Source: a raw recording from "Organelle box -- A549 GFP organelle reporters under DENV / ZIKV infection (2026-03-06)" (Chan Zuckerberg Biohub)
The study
Live A549 human lung adenocarcinoma cells, each well carrying one GFP-tagged organelle marker, were imaged in 3D every 6 hours on a spinning-disk confocal in four conditions: two uninfected replicate wells, one Dengue-virus well and one Zika-virus well. The virus dose is not given.

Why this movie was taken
It is one field of an uninfected control well (A6), to be compared with infected fields carrying the same marker (17 uninfected, 9 Dengue, 8 Zika). It was not chosen for what it shows. Left panel: GFP-tagged PEX3, a marker for peroxisomes, as a maximum projection that may not span the cells' whole depth; gamma 0.7, fixed contrast, brightest parts can saturate. Right panel: label-free phase of the same field, one plane, reconstructed from brightfield. Scale 0.353 µm per pixel; the fluorescence is reduced in size. There are only 4 frames, at 0, 6, 12 and 18 h after the first; filming began a few hours after virus was added to the infected wells. Cells can move, divide or detach unseen between frames. Bleaching, drift and focus are not corrected. Fields of one well may overlap and are not independent replicates.

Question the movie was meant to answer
In cells without virus, how do the PEX3 signal (amount, distribution) and the cells' number, shape and position compare across 18 h, as a baseline for infected wells?

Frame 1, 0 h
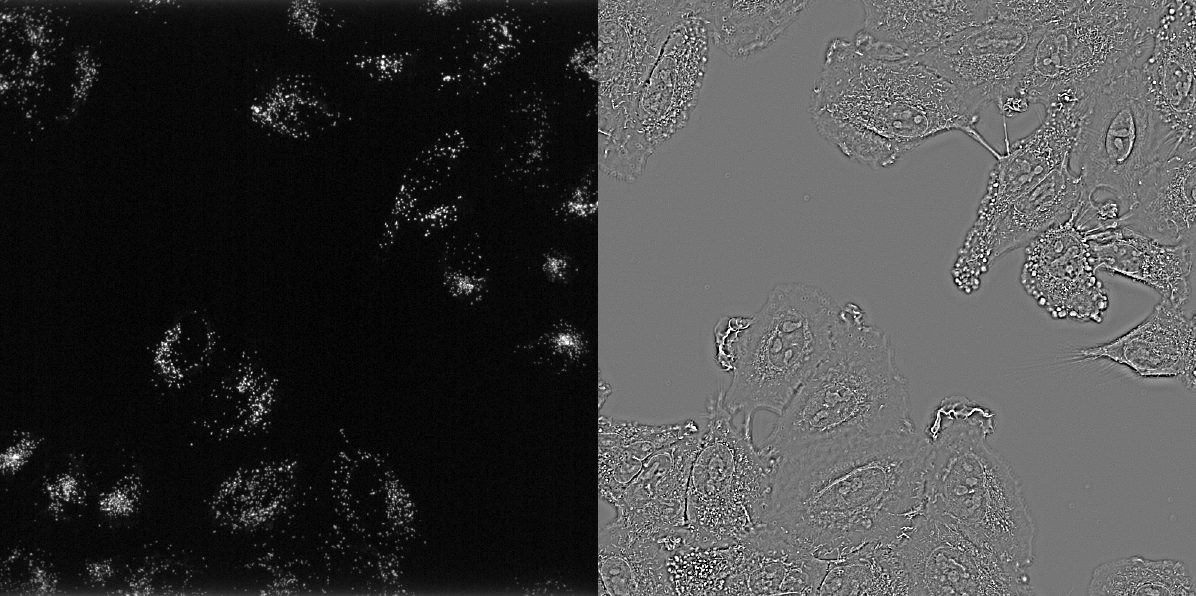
These A549 cells, a lung epithelial cancer line, carry GFP on PEX3, a peroxisomal membrane protein. In other work PEX3 receives PEX19, the chaperone that delivers new membrane proteins, and so helps build and maintain peroxisomes. These organelles shorten very-long-chain fatty acids, make ether-lipid precursors, break down peroxide and host the antiviral adaptor MAVS. They multiply by growth and division, are removed by pexophagy, and travel on microtubules. Dengue, Zika and West Nile infections have been reported to lower peroxisome number; Dengue and Zika capsid proteins bind PEX19, yet Zika capsid caused the loss in A549 cells even when it could not bind PEX19 [PMC8874546]. The comparison therefore needs to know how peroxisomes vary in uninfected cells.

At the start the cells form adherent islands that cover roughly 60% of the substrate. Most are flat and well spread, and no cell is plainly rounded for division. Some at the free edge raise ruffles, so protrusion is under way. One tapers to a point trailing a fan of straight fibres, more likely retraction fibres left by a withdrawing edge than new protrusions. Several edge cells carry refractile beads along their margins and tips, perhaps small blebs or vesicles, and one cell is packed with granules.

PEX3 marks many separate puncta with little diffuse signal, as expected for protein held in peroxisome membranes. Peroxisomes gather around the nuclei, leaving the thin margins sparse. Some cells cluster them tightly on one side, while others spread them around or across the nucleus, so organization already differs between neighbours without virus.

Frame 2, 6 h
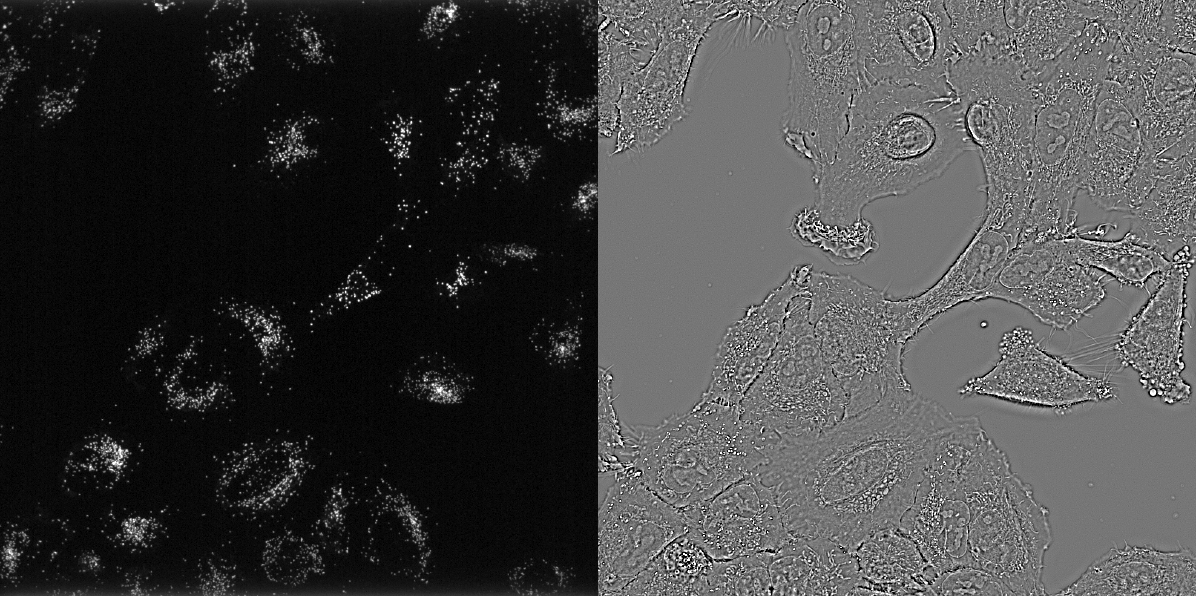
Uninfected A549 cells are crawling and stretching across open substrate, so the separate islands have joined and cell cover has risen from about 60% to almost three quarters of the field. An elongated cell now spans the main gap, probably pulled between contacts at both ends, and its peroxisomes trail along its narrow body as well as gathering near the nucleus. That fits organelles tethered to microtubules that realign as a cell lengthens. The upper-left group has also met its neighbours at the top of the gap, where a fringe of retraction fibres hangs from the new bridge. Another edge cell pushes a broad ruffle into the gap, as expected of Rac- and actin-driven protrusion. A separate cell, with a beaded bleb-like corner, is linked to its neighbour by fine fibres, probably retraction fibres left as they moved apart.

At the top of the lower island, three cells and three peroxisome clusters lie where two lay before. A division or an arriving neighbour could explain this; no mitosis is caught.

PEX3 stays punctate, and its total rises only about as much as the covered area, so there is no overall gain or loss per area of cell. In one large cell that barely moved, peroxisomes lie more along the nuclear rim than over the nucleus, so they rearrange without virus.

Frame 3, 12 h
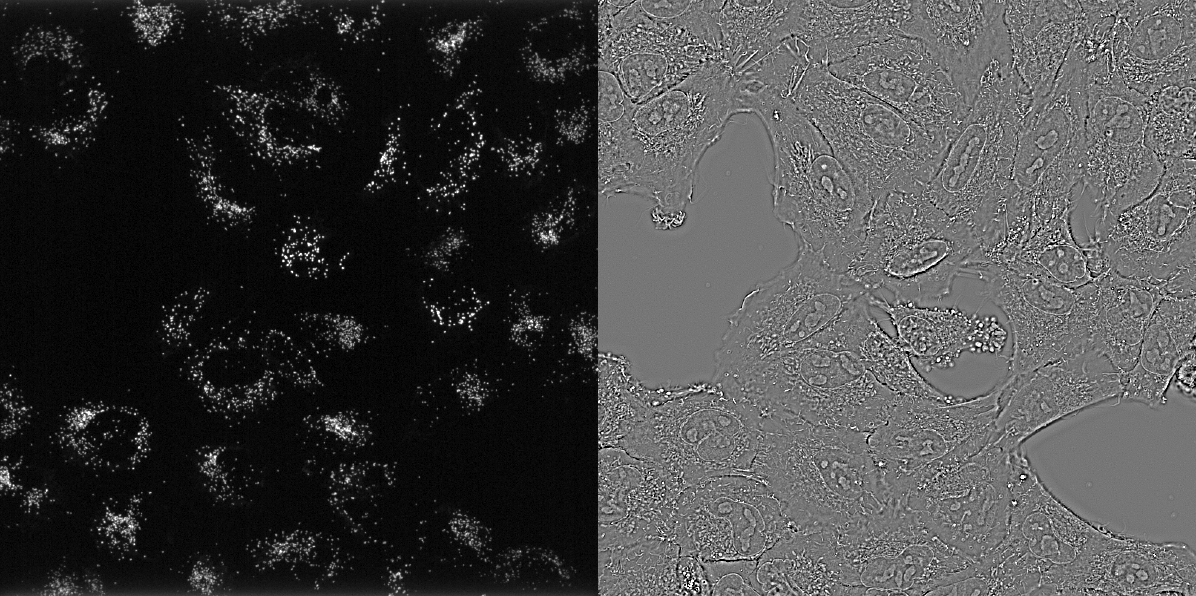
The uninfected cells are closing their gaps through spreading, crowding and probably proliferation, and now cover about 86% of the field. The contact made earlier across the top of the left gap has thickened into a broad band of cells, leaving one large left-hand opening and a smaller one at lower right. More nuclei and peroxisome clusters fill the field. Where one very large cell lay in the lower island, two cells now flank its place, each with a smaller PEX3 signal that together roughly match the earlier one. It may have divided unseen, though neighbours could also have moved in. At the field's border a rounded, refractile body is cut off by the edge; it could be a detaching, dying or dividing cell.

The stretched bridging cell is gone. A compact cell nearby carries similarly sparse, bright PEX3 puncta and may be the same cell after one end let go, with its peroxisomes drawn back around the nucleus. Inside a small remaining gap, a granular cell has a lobed, bleb-like end. It resembles the separate cell with a beaded corner at 6 h and may be that cell, so the lobe could be protrusion or stress.

PEX3 remains punctate. One lower-left cell, probably the same one, has gone from a one-sided cluster to a ring around its nucleus. Field-wide PEX3 is up by about a third since 6 h, but by only about a tenth per area of cell, so infected fields should be compared per cell.

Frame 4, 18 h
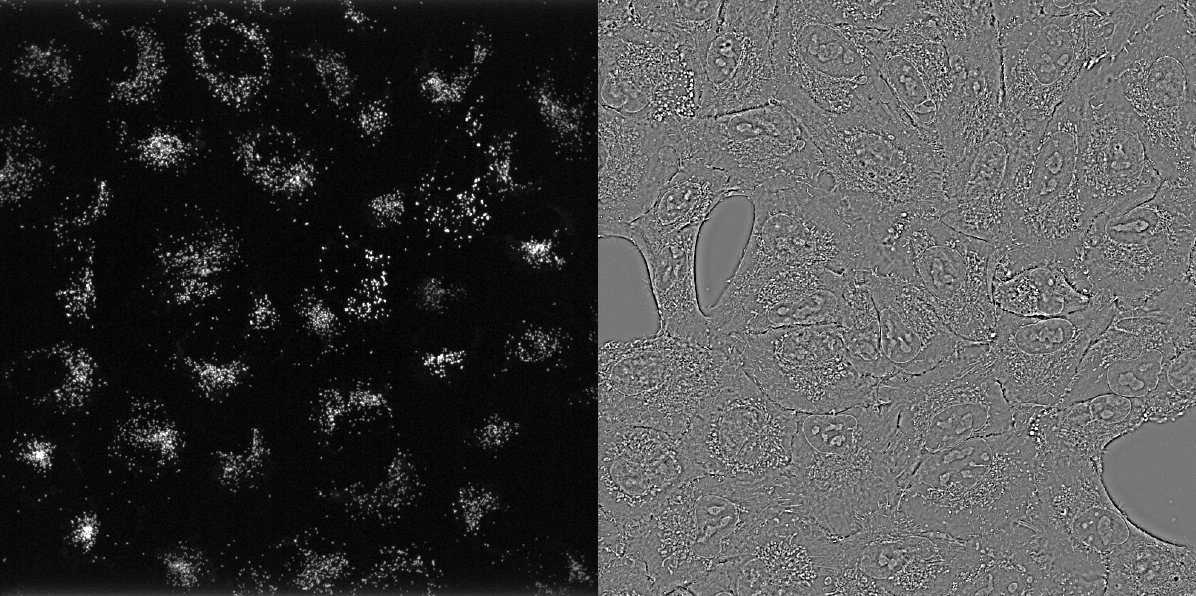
Uninfected A549 cells have nearly completed the sheet, which now covers about 96% of the field. They spread into most of the large left-hand opening, leaving two small spaces separated by a strap-like cell whose peroxisomes extend along its narrow body. The lower-right gap has shrunk by about half and is now the largest space left, near 1,000 µm². Most gap margins are smooth and concave, which suggests actomyosin tension between anchored neighbours, although crawling probably did much of the filling. Proliferation may add cells, but again no rounded mitotic cell is caught, and the rounded body at the border has gone.

The gap around the lobed, granular cell has closed and its bleb-like end is gone. That cell may have re-spread, which would favour protrusion over terminal stress, but its identity is uncertain in the crowd. The compact granular cell still visible there is not an obvious match: its PEX3 is unusually dim, more like that of a neighbour at 12 h.

PEX3 remains punctate, without obvious loss or diffuse redistribution. Neighbouring cells still carry rings, crescents or compact clusters, while a few keep sparse, conspicuously bright puncta, suggesting cell-to-cell differences in PEX3 level or peroxisome size. Crowding therefore goes with changes in peroxisome position and field total, while signal per area of cell stays nearly level; infected fields need comparison at matched density.

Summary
Uninfected A549 cells spread, crawl and probably divide until open substrate is nearly filled, while their peroxisomes remain discrete organelles arranged mainly around the nucleus. At 0 h the cells formed separate islands with ruffled free edges. By 6 h the islands had met at the top of the gap, and a stretched cell bridged it, its peroxisomes drawn out along its narrow body, as expected of organelles carried or tethered on microtubules. By 12 h the bridging cell had lost that shape and the gap had broken into separate openings. At 18 h only two small left-hand spaces and a reduced lower-right gap, the largest of the three, remained.

PEX3, which in other work supports peroxisome membrane assembly, stayed in puncta throughout. Those puncta formed rings, crescents or compact clusters in neighbouring cells, and arrangements changed as cells moved and crowded. A balance of peroxisome growth, division and pexophagy could keep the population steady, but the movie cannot show that turnover. No clear mitosis was caught (one rounded body at the border at 12 h is ambiguous), so division is inferred.

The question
The movie answers this partly. Cells cover about 62, 74, 86 and 96% of the field at 0, 6, 12 and 18 h, and countable nuclei rise from about 30 to just over 40, including partial cells at the borders. Total PEX3 signal rises about 1.7-fold, close to the 1.6-fold rise in covered area, so signal per area of cell stays within about 10%. Three other uninfected fields, from two wells, hold it within about 15% as they fill. PEX3 stays punctate and largely perinuclear in all four frames. Cells change from islands with free edges to a crowded, nearly closed sheet.

Division and arrival from outside cannot be separated. Bleaching, focus, saturation and incomplete depth limit claims about amount; signal per area is not a per-cell measure. Virus effects need infected fields compared per cell at matched density.

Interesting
1. A few cells carry sparse, unusually bright PEX3 puncta at every time. At 0 h two lie side by side, so the trait may be inherited, but lineage is not followed. The puncta are clearly brighter but mostly not measurably wider, and the brightest saturate, so more PEX3 per organelle, fewer larger peroxisomes after reduced division, or tight clusters all remain possible; in yeast, high Pex3 drives peroxisome clustering [PMC12238565]. Track cells every few minutes, stain PMP70 and catalase at super-resolution, and perturb DRP1 or PEX11β.

2. Peroxisome layout seems to follow cell shape: strung along the bridging cell (6 h) and the strap-like cell (18 h), but rings or clusters in broader cells. Microtubule geometry could set this; in other cells peroxisomes move on microtubules and MIRO1 shifts their distribution [PMC5888202]. Confidence is moderate, from few cells. Image tubulin with PEX3, impose shapes on micropatterns, and test nocodazole or Miro1 loss.

3. Ruffles sit on outward-bulging edges at 0 and 6 h and on one small protrusion at 12 h, while smooth, concave margins appear beside the bridging cell at 6 h and dominate by 18 h. Edge shape may choose the mode: in other epithelia cells crawl at convex edges and close concave ones by actomyosin purse-string [PMC12527913]. Confidence in the shape change is moderate, in the mechanism low. Image actin and myosin at minute intervals, with Rac or myosin inhibitors.

